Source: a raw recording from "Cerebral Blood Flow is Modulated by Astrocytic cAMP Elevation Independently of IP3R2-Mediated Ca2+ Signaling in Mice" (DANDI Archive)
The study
The authors ask whether a rise in cAMP in mouse cortical astrocytes changes blood vessel diameter, and whether this needs calcium release through IP3R2. bPAC, a bacterial enzyme that makes cAMP under blue light, is expressed in astrocytes by AAV. Control mice, IP3R2 knockouts, startle and whisker stimulation serve as comparisons.

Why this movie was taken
It is one of many recordings, here testing astrocyte calcium around a blue-light pulse in a bPAC mouse (C57BL/6j female, 10 weeks, awake; session labelled rec1). Somatosensory cortex is seen from above with a one-photon macroscope. Left: fluorescence of a red astrocytic calcium indicator, brighter as calcium rises; vessels are dark and single cells are not resolved. Right: smoothed change from the first 14 s (mid-grey none, white brighter, black dimmer; black to white is -63.9% to +63.9%). The pulse is expected at about 14 s, but is neither stored nor clearly visible in this file. The clip is an excerpt, 0 to 89.4 s, 150 frames about 0.6 s apart, each averaging 3 raw frames taken at 5 Hz. Blood volume, movement and bleaching also change brightness; motion and bleaching are uncorrected. Scale not recorded. Not chosen for its content; may be uneventful.

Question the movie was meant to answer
Does the astrocyte calcium signal change around the expected light pulse, and if so when, where and in which direction?

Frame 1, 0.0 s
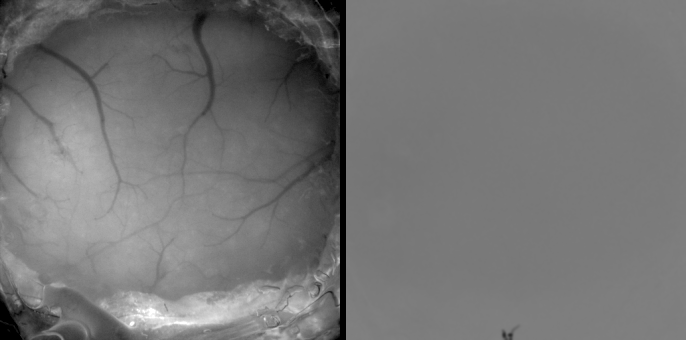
The astrocytes of this awake mouse's somatosensory cortex are near their baseline calcium level: the change map is almost uniformly mid-grey over the tissue, only 3 to 5% below the mean, with no patch or wave of activity. That baseline comes from these same first 14 s, so it means "typical for this period", not "low calcium".

Astrocytes tile the cortex and wrap its vessels with endfeet, and here their indicator signal pools into a diffuse glow. The glow is strongest on one side of the window, whose anatomical direction is not recorded; more expression or stronger illumination could explain this bright side as easily as more calcium. Pial vessels stand out dark because blood absorbs light and carries no indicator; they taper into fine branches that supply or drain the cortex, though arteries and veins cannot be told apart securely here.

In astrocytes generally, Gq-coupled receptors such as those for noradrenaline raise calcium through IP3R2 on the endoplasmic reticulum. cAMP is a separate messenger, normally raised through Gs-coupled receptors. bPAC bypasses those receptors, so blue light should raise cAMP directly in the cells expressing it. The test is whether calcium then follows. Because the mouse is awake, arousal or movement could also raise astrocyte calcium, and dilating vessels could dim the signal without any calcium change.

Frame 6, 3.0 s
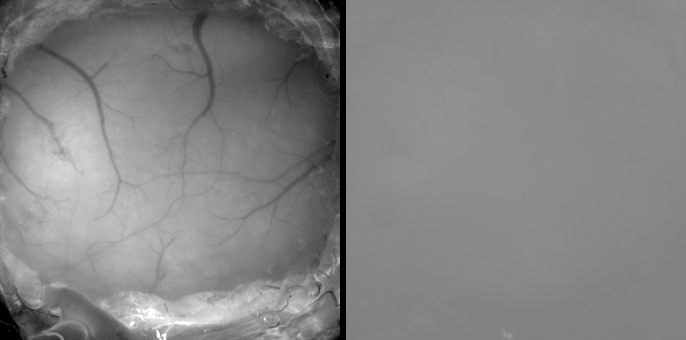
Astrocytes across the whole window probably begin a spontaneous calcium rise here, about 11 s before the expected pulse, so bPAC activation is an unlikely cause. The change map holds steady until about 1.2 s, then lightens step by step to 3.0 s, moving the central cortex from about 2% below to about 7% above the baseline mean. The rise is broad, with no wavefront or local origin, and in the raw view it is easiest to see on the already bright side.

Near-synchronous onset over so much tissue fits a shared input better than spread from cell to cell. In awake mice, arousal or movement releases noradrenaline widely, and astrocytes respond through Gq receptors and IP3R2 within seconds. That is a guess here, as behaviour is not shown. Pial vessels keep their visible width, but less blood in unresolved vessels could also brighten the tissue. The brain does not measurably shift sideways, so displacement is not the cause. The first 14 s is therefore not a flat baseline.

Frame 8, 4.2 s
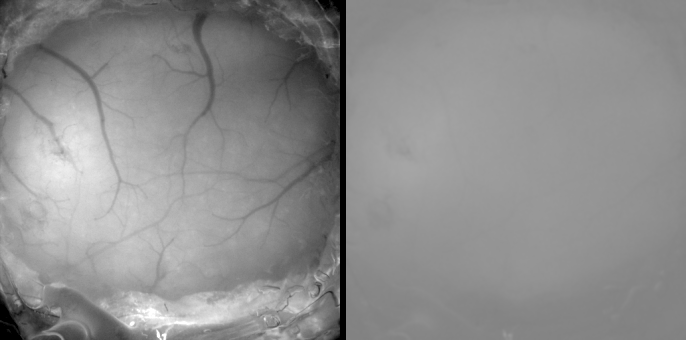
The astrocyte network is still driving its calcium up, but the climb is starting to ease: the central cortex gains about 4 points by 3.6 s and only 2 to 3 more by 4.2 s, reaching about 13% above the baseline mean. The rise remains window-wide, with the bright side slightly ahead at about 17%, and no front crosses the tissue. The bone and cement rim brightens less than the cortex, so a lamp fluctuation is a weaker explanation and a signal from the indicator-bearing tissue a stronger one.

Two small patches on the bright side lag behind, one of them around the dark blot where a pial vessel ends. Overlying blood or fewer labelled astrocytes there, perhaps at a virus injection site, could explain this.

Pial vessels show no visible width change, so visible constriction is not producing the brightening. A gradual build over about 3 s suits store release after a shared neuromodulatory input, probably noradrenaline, though this movie tests neither the input nor IP3R2. The expected pulse is still about 10 s away.

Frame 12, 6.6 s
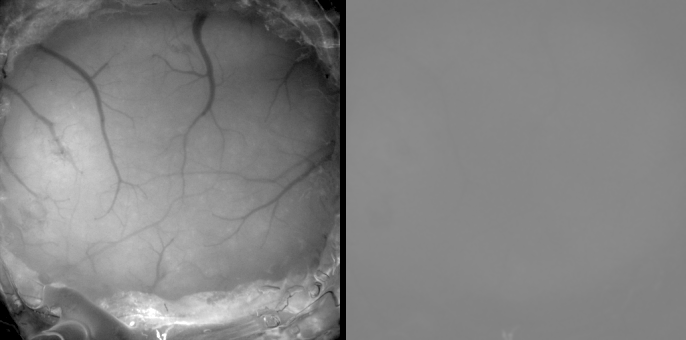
The window-wide calcium rise peaks at about 4.2 to 4.8 s and then collapses: the central astrocyte signal falls from about 13% above the baseline mean to about 4% by 6.6 s, with the steepest drop in the last step. The fall is as widespread as the rise. The dim side and one margin peak about 0.6 s later than the centre, but no front can be followed, and the bright side's lead and its two weaker patches fade with the rest. This fits a brief shared input ending, after which SERCA pumps refill the endoplasmic reticulum and membrane pumps and exchangers export the rest.

The fall is about as fast as the rise, at up to 5 points per 0.6 s, and is quick for astrocyte calcium: locomotion and startle signals in awake mouse cortex typically run for more than 10 s (PMC5524333). Extra blood could help dim the tissue: two large pial vessels now appear as faint darker traces in the change map, and the brain does not measurably shift sideways to produce them. The whole transient peaks and begins to fall well before the expected pulse, so bPAC is not needed to explain it.

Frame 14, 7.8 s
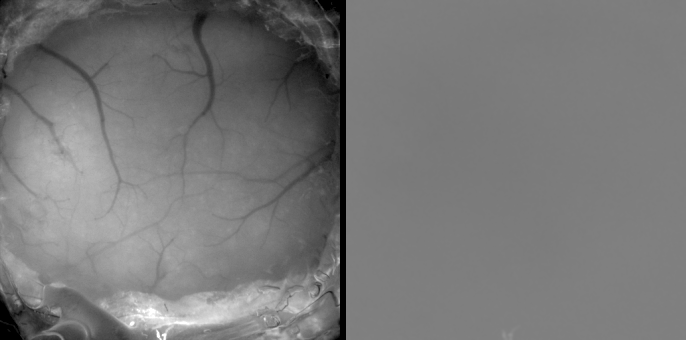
The astrocytes are still clearing their calcium rise. Over these 1.2 s the central signal drops from about 4% above the baseline mean to 2 to 3% below it. Because the transient itself raises that mean, and the tissue sat slightly under it before the rise, this is roughly the earlier resting level and not yet evidence of an undershoot. The fall has not levelled off, however: the last step still removes more than 2 points. The bright side and neighbouring central cortex, part of which led the rise, end marginally lower than the rest, a difference too small to call local suppression.

The faint dark vessel traces persist at 7.2 s but are almost gone by 7.8 s, and the pial vessels keep their visible width. The brain does not measurably shift sideways, so displacement does not explain the traces; a brief gain of blood in these vessels is a simpler reading, though a small focus change remains possible. Pumps clearing calcium after a short arousal input remains the likely account, with about 6 s left before the expected pulse.

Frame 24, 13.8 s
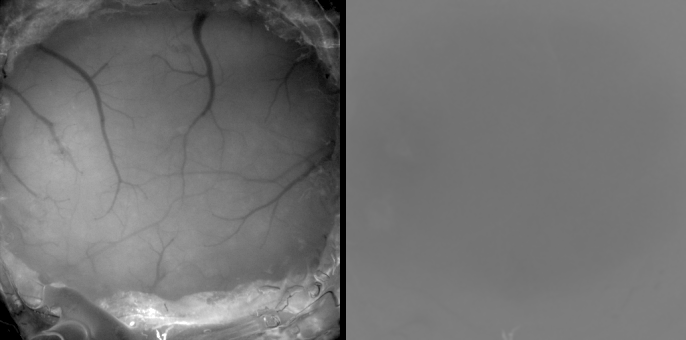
The astrocyte signal keeps falling after the transient, then settles at a low plateau: the central cortex reaches about 6% below the baseline mean by 9.6 s, is lowest at about 7.5% below near 11 s, and stands at 6% below at 13.8 s, with the bright side one to two points lower. This is 3 to 4 points under the level at which the recording began, so a modest undershoot is likely.

The dip follows the cortex, while the bone and cement rim stays nearer the mean, so a lamp drift is unlikely. The two patches on the bright side that lagged in the rise now dim less than their surroundings, as expected if they hold less responsive indicator.

Continued calcium clearance, perhaps with partly emptied stores limiting spontaneous release, could produce this low. A delayed rise in tissue blood volume after arousal could too, although pial vessels show no visible widening; bleaching may add a little. With the pulse imminent, a later return to the mean could be simple recovery and would not by itself show a bPAC response.

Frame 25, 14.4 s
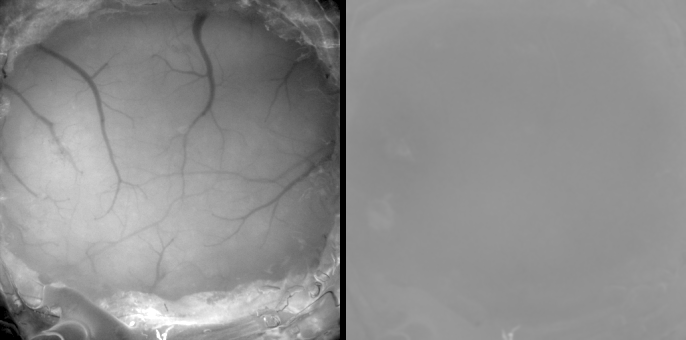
The tissue signal jumps across the whole window at the expected pulse time, but this is probably not yet an astrocyte calcium response. In a single 0.6 s step the central cortex goes from about 6% below the baseline mean to about 10% above it, covering in one step what the earlier calcium rise built over roughly 3 s. The bone and cement rim, which lagged in that rise, gains 11 to 13 points, close to the 13 to 16 of the cortex. The two patches that responded weakly before now stand out as brighter than their surroundings.

A signal shared by tissue without indicator points to extra light from the blue pulse. Two control recordings with a 1 s pulse timed at 14.2 to 15.2 s jump by 10 to 12 points in this same step. Some red indicators also brighten directly under blue light (R-GECO1 does, RCaMP does not: PMC3586699). bPAC may now be making cAMP, but this movie does not report cAMP, and calcium following it would probably take longer. Pial vessels keep their visible width. A rise that outlasts the pulse and favours cortex over rim would be better evidence of calcium.

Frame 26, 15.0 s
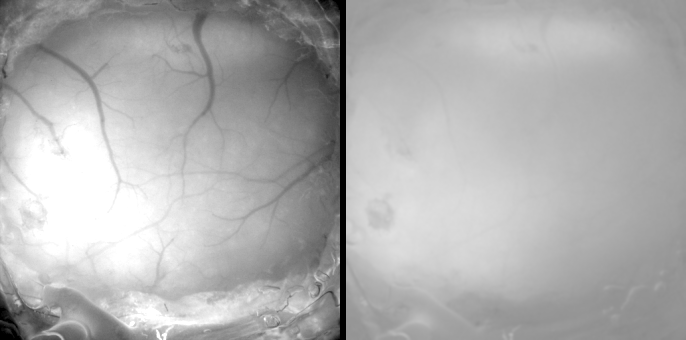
The indicator-bearing cortex now brightens steeply, and astrocyte calcium is probably most of it. Within 0.6 s the bright side climbs from about 6% to about 41% above the baseline mean and the centre from about 10% to 36%, while the dim side reaches only 19%. A second, weaker band stands out along the far margin, near a large pial vessel, at about 34%. The rim gains much less, from nothing to 7 points.

This is not simply more of the 14.4 s jump: the two patches have reversed and again lag their surroundings, as in the spontaneous rise. The extra signal therefore seems to follow responsive indicator, perhaps where viral expression is richest, although the rim's small gain suggests that scattered light contributes.

bPAC-made cAMP could be driving store release. A startle to the light or direct blue-light brightening of the indicator would be as fast, but in two control recordings the signal falls by about 4 points in this step and does not climb, which makes both less likely. Those are other mice, so this comparison is supportive, not decisive. Pial vessels show no clear width change, so visible constriction does not explain the rise. Persistence will help separate these.

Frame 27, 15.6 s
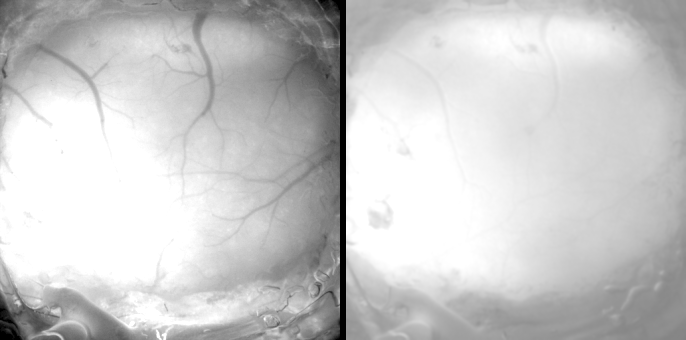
The astrocytes are probably now in a strong calcium rise across the whole labelled cortex. In 0.6 s the central cortex climbs from about 36% to about 53% above the baseline mean, some four times the spontaneous peak. The far margin reaches nearly 60%, while much of the bright side passes the map's +64% limit, so its true size cannot be read. Most of the rim gains only slightly, which weakens added light as the main source of this step. The two patches still lag, as in the spontaneous rise.

A constant light leak would give a step, not this continued growth, and in two control recordings the leak is gone by now and the signal is back at its pre-pulse level. Store release driven by bPAC-made cAMP therefore fits better than startle or gradual blue-light activation of the indicator. In cultured astrocytes, a light-driven Gs receptor does raise calcium through adenylyl cyclase and phospholipase C, largely by released ATP (PMC4169180), but not every astrocyte couples cAMP to calcium: in olfactory bulb a beta agonist raised cAMP alone (PMC13355343). Pial vessels appear as darker traces in the map but keep their width where visible; blood carries no indicator, so a smaller gain over vessels needs no dilation.

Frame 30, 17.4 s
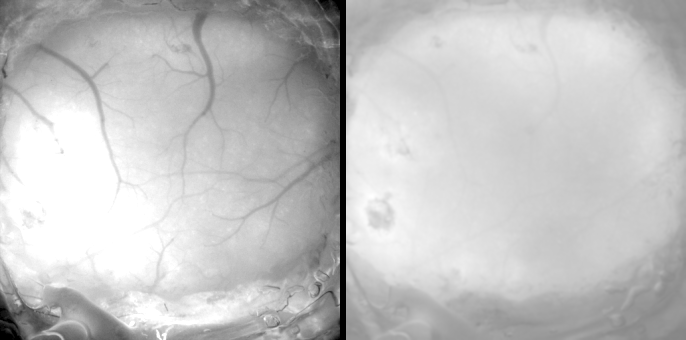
The astrocytes' calcium rise has passed its peak, at about 15.6 to 16.2 s over most of the cortex, and clearance now probably outpaces release. The central cortex eases from about 53% to 40% above the baseline mean, and the bright side drops back within the map's limit. A pial vessel there reappears because the saturated glow recedes, not because it dilates.

The decline is graded, with no sudden window-wide drop, and the rim changes little. In control recordings the light leak ends by 15.6 s, so light switching off does not account for it, and pumps clearing calcium do. A blue-light-activated indicator is also a poor fit, since R-GECO1 in that state decays with a half-life under 1 s after the light (PMC3586699), whereas the signal here grew before it fell. It is still about three times the spontaneous peak.

The course is uneven: the dim side peaks last, near 16.8 s at about 43%, and holds up while the bright side and centre fall, leaving a dimmer centre. Weaker light or expression there, slower calcium handling, or extra blood in unresolved central vessels could explain this; visible pial vessels show no clear width change. The early peak fits a brief drive, and the lack of such a rise in controls favours bPAC-made cAMP over startle.

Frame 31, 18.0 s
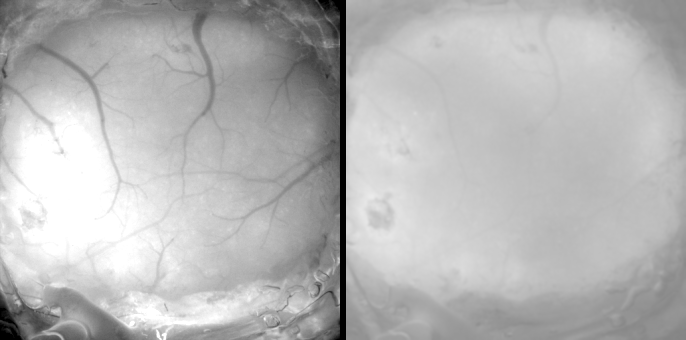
The astrocytes are probably still clearing calcium, and the signal now falls faster than just after its peak. In 0.6 s the central cortex drops from about 40% to 32% above the baseline mean, and the bright side and far margin lose about 10 points as well, with no retreating front. The two patches remain below their surroundings, so the remaining signal still follows responsive indicator.

The rim dims too, by 2 to 4 points, less than cortex. Scattered light from the fading cortex is the likeliest reason, because in recordings with a timed pulse the light has been off for almost 3 s by now.

Fine pial branches reappear on the bright side because the raw glow there saturates less; the main vessels keep their width, so visible dilation does not explain the decline. The signal remains about two and a half times the spontaneous peak. This recording alone does not separate bPAC from startle, but two control recordings stay at or below their pre-pulse level here, which favours bPAC.

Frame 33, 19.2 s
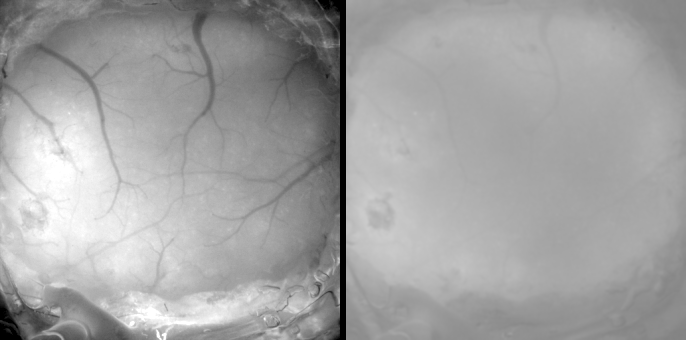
The astrocytes are probably still clearing calcium, a little more slowly than at 18.0 s. The central cortex drops from about 32% to 20% above the baseline mean in two similar steps of about 6 points, so it now sits one and a half times as high as the spontaneous peak. The bright side and far margin lose slightly more, 14 to 15 points, but started higher, leaving a brighter outer cortex around a dimmer centre. Their shared timing, with no moving front, suggests pumps working in parallel across the network after the drive weakened, rather than a wave withdrawing.

The two patches remain below their surroundings and the rim dims less than cortex, so the fading signal still follows responsive indicator. Recovery of a blue-light-activated indicator is a weaker account, because the signal went on growing after the light should have ended. More blood in unresolved central vessels could deepen the centre; the visible pial vessels keep their width, and branches on the bright side emerge only as glare recedes. A brief response is clear. Neither startle nor light alone produces one like it in two control recordings, so bPAC is the likelier cause.

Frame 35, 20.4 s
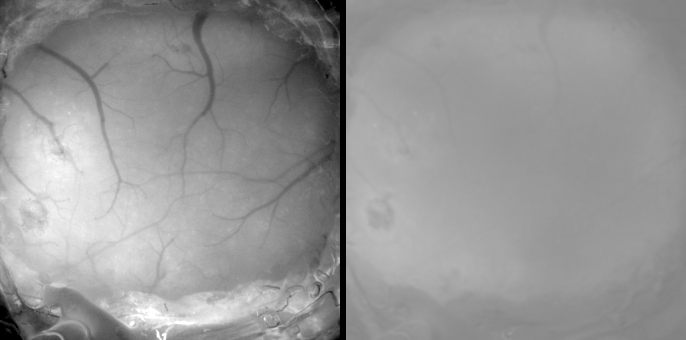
The astrocytes are probably still clearing calcium, but the fall is slowing clearly. The central cortex drops from about 20% to 13% above the baseline mean over 1.2 s, about 4 then 2 points per step, and is now level with the spontaneous peak. Slower absolute loss as the signal shrinks is what calcium pumps would produce as their load falls.

The bright side keeps about 21% and the margins between 12 and 19%, so the dim centre broadens as the whole tissue fades. This is uneven decay, not a front moving through the network. Astrocytes on the bright side may have started with more calcium or still be receiving some drive. Extra blood in unresolved central vessels could also contribute, although visible pial vessels show no clear width change. The two patches remain weak, so the signal still follows responsive indicator. About 6 s after the expected pulse the centre has lost most of its response but is still well above its pre-pulse low, so whether it will return fully or hold a plateau is open.

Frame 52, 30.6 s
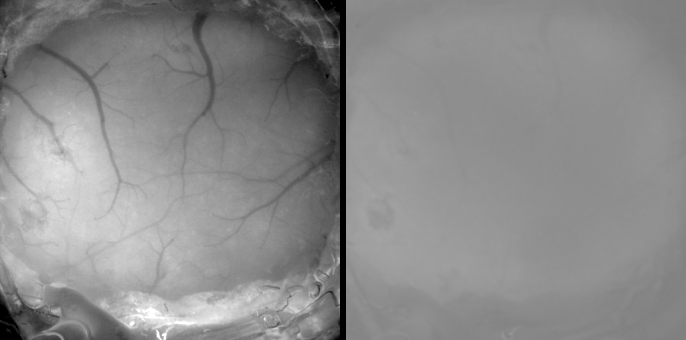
The astrocytes slow their clearance to a low elevation, on which a small, brief second rise appears. The central cortex slips to about 9% above the baseline mean by 23.4 s, climbs from about 25 s, peaks near 16% at 27.6 to 28.2 s, and by 30.6 s is back at about 8%, just below its level before the bump. The bright side stays highest, about 13% at the end, and no front crosses the tissue.

More than 16 s after the expected pulse, the cortex remains above its low pre-pulse level. Lingering cAMP or continued low-level store release could sustain this. The bump is a different matter: it adds only about 7 points, less than half the spontaneous transient, and is largest on the dim side and smallest on the bright side, the reverse of the light response. A separate arousal or movement input therefore fits it better than renewed bPAC drive.

During the bump the wide pial vessels briefly turn from darker to brighter than the tissue beside them, then darken again, with no visible width change. Slightly less blood in them could do this, and blood changes in unresolved vessels may add to the tissue signal.

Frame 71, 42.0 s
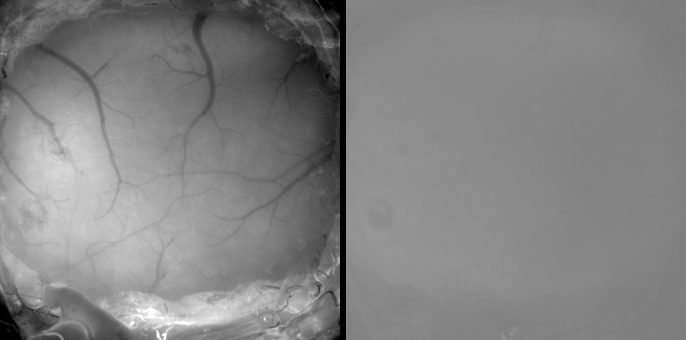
The astrocytes continue toward rest, but slowly and not completely. From about 8% above the baseline mean, the central cortex eases to about 5% by 32.4 s, makes two small bumps of about 3 points at 36 and 38.4 s, and stands at about 4% at 42.0 s. The bumps could be weak arousal events. The bright side falls too but stays about 4 points higher, and its weak patch still lags.

This is a slow tail and not a flat plateau, yet it is still sizeable: the centre sits about 11 points above its pre-pulse low and 8 above where the recording began. Lingering cAMP or continued low-level store release could leave such a tail. Recovery from the earlier undershoot could explain only part of it.

Faint vessel traces fade from the map. Two of the large pial vessels measure about 2 to 4% wider from 36 s than before the pulse, too little to see by eye, while a third does not change. A slight dilation or fuller vessel would fit, but so small a change has no secure cause here, and any blood contribution to the tissue signal must be subtle or lie in unresolved vessels.

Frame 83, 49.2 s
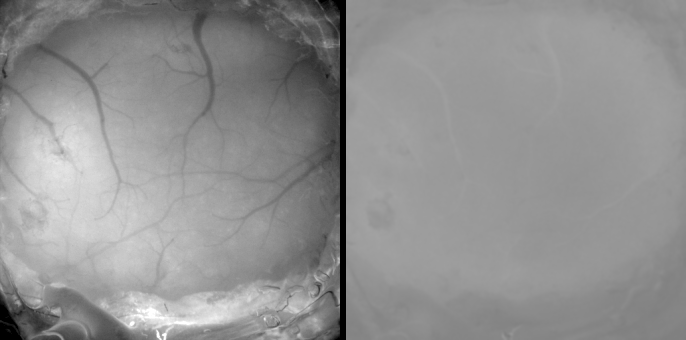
The astrocytes probably start a new, window-wide calcium rise about 34 s after the expected pulse. The central cortex drifts from 4 to about 5% by 46.8 s, then lifts to 7% by 48.0 s and to about 11% at 49.2 s. This matches the first spontaneous peak in level, but because it starts from a raised tail it adds only about 7 points, less than half of that event. The dim side gains most and the bright side least, the reverse of the light response, and one corner of the rim brightens almost as much as cortex, so part of the change may not come from indicator. With no spreading front, a shared arousal input such as noradrenaline seems likelier than delayed bPAC action, though behaviour is not shown.

Three wide pial vessels now brighten more than the tissue beside them, and two of them narrow by about 2 to 4%, while a fine vessel tree darkens at the same moment. Defocus would blur every vessel and widen it, so less blood in the wide vessels with more in the fine ones is the better reading. Other work finds that large draining and meningeal veins lose haemoglobin at the onset of running, before cortical vessels gain it (PMC11931294). Such shifts could add to or subtract from the tissue brightening.

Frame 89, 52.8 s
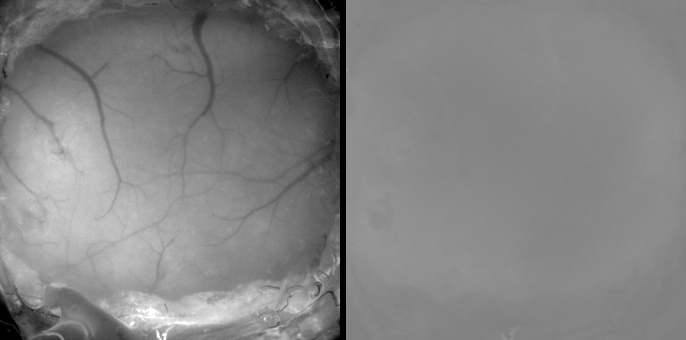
The astrocytes probably end this calcium rise quickly and start clearing it, so the event is brief, like the spontaneous one before the pulse. Central cortex holds near 10 to 11% above the baseline mean until 50.4 s, then falls from about 51 s, and by 52.8 s is at about 3%, close to where it stood before the rise. The dim side peaks about 1 s later than the centre, and both it and the bright side still stand near 6%. No continuous front can be followed, so a shared input that has ended, with pumps then working in parallel, fits better than spread between cells. The weak patch loses contrast as its surroundings fade, again as expected if it holds less responsive indicator.

The bright vessel traces fade over the same seconds and are faint at the end, while the vessels look crisper without visible widening. Blood returning to the wide vessels fits this better than refocusing, and could also help dim the tissue. Such a short transient says little about lasting bPAC action.

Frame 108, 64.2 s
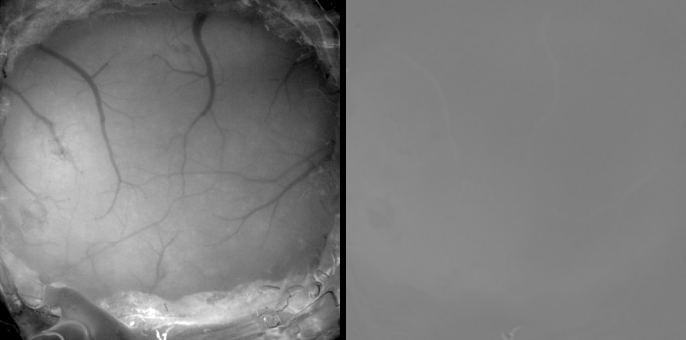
The astrocytes settle close to rest, broken by one brief rise that is probably another spontaneous calcium fluctuation. After 52.8 s the central cortex reaches the baseline mean by 53.4 to 54 s and lies 1 to 2% below it to 57.6 s. It then lifts about 8 points across the window, peaking near 7% at 60.0 s, and falls back to the mean by 62.4 s, changing little afterwards. The rise is about as large as that at 49 s and half the spontaneous transient before the pulse, with no visible front, so weak arousal or movement is a likelier cause than bPAC 45 s after the expected light. The bright side stays about 3 points higher and its weak patch still lags, leaving at most a slight residue of the large response.

Bright vessel traces return from about 55 s, strengthen as the rise begins, fade by 62.4 s and faintly reappear at 64.2 s. They show at both low and raised tissue signal, so whatever makes them, probably less blood in these vessels, does not simply set the tissue brightness. The brain does not measurably shift sideways, and the pial vessels keep their visible width.

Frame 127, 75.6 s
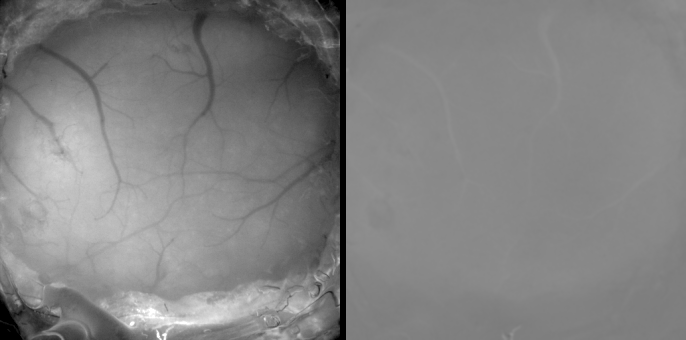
The astrocytes finish settling, then probably begin another window-wide calcium rise about a minute after the expected pulse. From 64.2 s the signal slips until the central cortex lies 2 to 3% below the baseline mean at 67.8 to 72 s, about the level at which the recording began. The large response has therefore left little or no residue there, which argues against a lasting calcium elevation from bPAC. The cortex starts to recover by 73.8 s and climbs to about 4% above the mean by 75.6 s, mostly within the last 1.8 s.

The rise has no visible front, is strongest on the dim side, and the weak patch still lags, so a brief shared input such as arousal-released noradrenaline remains the likelier cause. The wide pial vessels brighten more than nearby tissue, as at 49.2 s, and again a fine vessel tree tends to darken instead. Defocus would lighten both, so less blood in the wide vessels is the better reading; one of them narrows by about 3%, too little to see by eye. Blood changes could also alter the apparent calcium rise.

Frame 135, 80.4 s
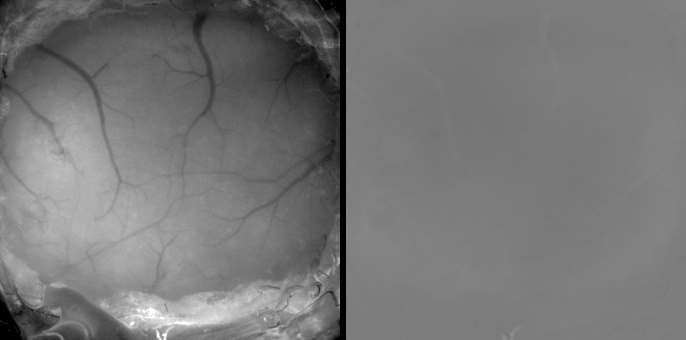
The astrocytes probably complete another brief calcium transient, and the signal then falls to rest or slightly below it. The central cortex peaks at about 6% above the baseline mean at 76.2 to 76.8 s, eases to 2% by 78.6 s, then drops faster until it sits about 3% below the mean at 80.4 s. The decline is window-wide, although the dim side holds about 9% until 77.4 s and is the last to fall; the bright side and far margin end about as low as the centre. The weak patch loses contrast as its surroundings fade. This fits a short shared input, perhaps arousal, followed by pumps clearing calcium in parallel across the network, with a slower or later decay on the dim side.

The low end resembles the dip after the first spontaneous transient, so a dip may follow such events without bPAC. Emptied stores could cause it, as could delayed extra blood, bleaching or both. The bright vessel traces weaken but persist faintly as the tissue dims, so they do not simply follow its brightness; pial vessels show no visible width change.

